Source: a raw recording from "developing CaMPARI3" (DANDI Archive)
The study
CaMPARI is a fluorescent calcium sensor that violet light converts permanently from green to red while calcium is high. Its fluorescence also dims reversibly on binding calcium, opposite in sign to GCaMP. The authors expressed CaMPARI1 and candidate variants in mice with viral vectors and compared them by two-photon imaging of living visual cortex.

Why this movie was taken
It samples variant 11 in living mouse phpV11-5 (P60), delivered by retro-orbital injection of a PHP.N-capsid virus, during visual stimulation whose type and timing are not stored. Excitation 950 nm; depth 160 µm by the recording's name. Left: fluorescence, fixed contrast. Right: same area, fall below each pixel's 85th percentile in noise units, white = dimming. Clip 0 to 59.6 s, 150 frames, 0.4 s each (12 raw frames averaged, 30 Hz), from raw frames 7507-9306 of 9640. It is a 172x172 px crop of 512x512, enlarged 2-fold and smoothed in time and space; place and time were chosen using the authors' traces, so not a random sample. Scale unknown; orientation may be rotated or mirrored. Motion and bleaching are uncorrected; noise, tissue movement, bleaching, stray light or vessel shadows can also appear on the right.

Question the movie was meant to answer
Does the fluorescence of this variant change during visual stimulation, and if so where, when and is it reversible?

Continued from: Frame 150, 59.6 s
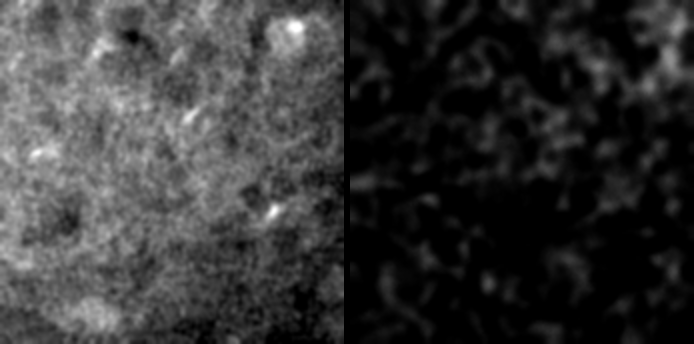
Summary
Neurons in this visual cortex carry CaMPARI variant 11, whose calmodulin binds calcium and dims the fluorescence. Spikes and synaptic input let calcium in, and as pumps and exchangers clear it the sensor should brighten again. The sensor fills the neuropil and two likely somata, one in a corner and one near the opposite edge.

For most of the minute the tissue stayed within about 2% of its bright, low-calcium level. Shallow dips shared by nearly the whole field came and went (1.2, 15.6, 22.0, 40.0, 47.2 and 56.0 s); photon noise broke them into lacy patches. From 27.6 to 28.4 s one compact patch lost about a tenth of its fluorescence. It had regained half by 29.6 s and most by about 30.0 s. The corner soma dimmed over its whole body at the same time, by about 6%, and again by about 7% at 30.4 s, with the field down about 2%. A broad area beside it was dimming at 59.6 s, too late to follow. The cells and fibres hardly moved in the imaging plane, and their contrast stayed within noise, so focal shifts are not needed to explain these changes.

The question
Fluorescence did fall locally and reversibly. The clearest fall lay on one side of an arch of sensor around a darker centre, probably part of a cell body. It developed within about a second, and the same arch came back in place while bright spots beside it hardly changed. That favours calcium over movement, bleaching or permanent conversion, but it did not repeat, and a very small depth shift cannot be fully excluded. The corner soma's dips (28.4, 30.4 s) may be weaker calcium rises; they barely exceed what noise gives areas of that size, and a neighbouring vessel could contribute. The field-wide dips may be neuropil calcium, which is known to be coherent over at least 200 µm (PMC5519560), or blood absorption, which changes even calcium-blind GFP by about 1% (PMC12119086). Another recording from this mouse and variant, less deep, shows a ring-shaped cell dimming by up to about 16% several times and recovering over a few seconds. The variant can therefore report activity here, and the few events in this field more likely reflect sparse or weak drive. Without stimulus times, none can be tied to visual stimulation.

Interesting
1. The 28.4 s event covers only one side of the arch. It could be a neuron whose rim is thick or in focus only there, or a dendrite curving past an unlabelled cell. Local calcium is the likelier cause, with moderate confidence. A z-stack, a calcium-insensitive second label and repeated timed stimuli would separate these.

2. The corner soma keeps a bright cap on one side throughout, and the cap dims with the rest of the body. That fits thicker cytoplasm beside a nucleus or a dendrite's base better than an unresponsive aggregate or lysosome, though a shared shadow would also dim both. A z-stack and staining for nuclei and lysosomes would tell.

3. Several sensor-poor gaps recur in the same places. They could be vessels, unlabelled cells, or nuclei of labelled neurons if the sensor is kept out of the nucleus. I am confident they are real structures, but not which. A vessel dye plus nuclear, neuronal and glial markers would identify them, show how many neurons the virus missed, and test whether vessels shade their neighbours.

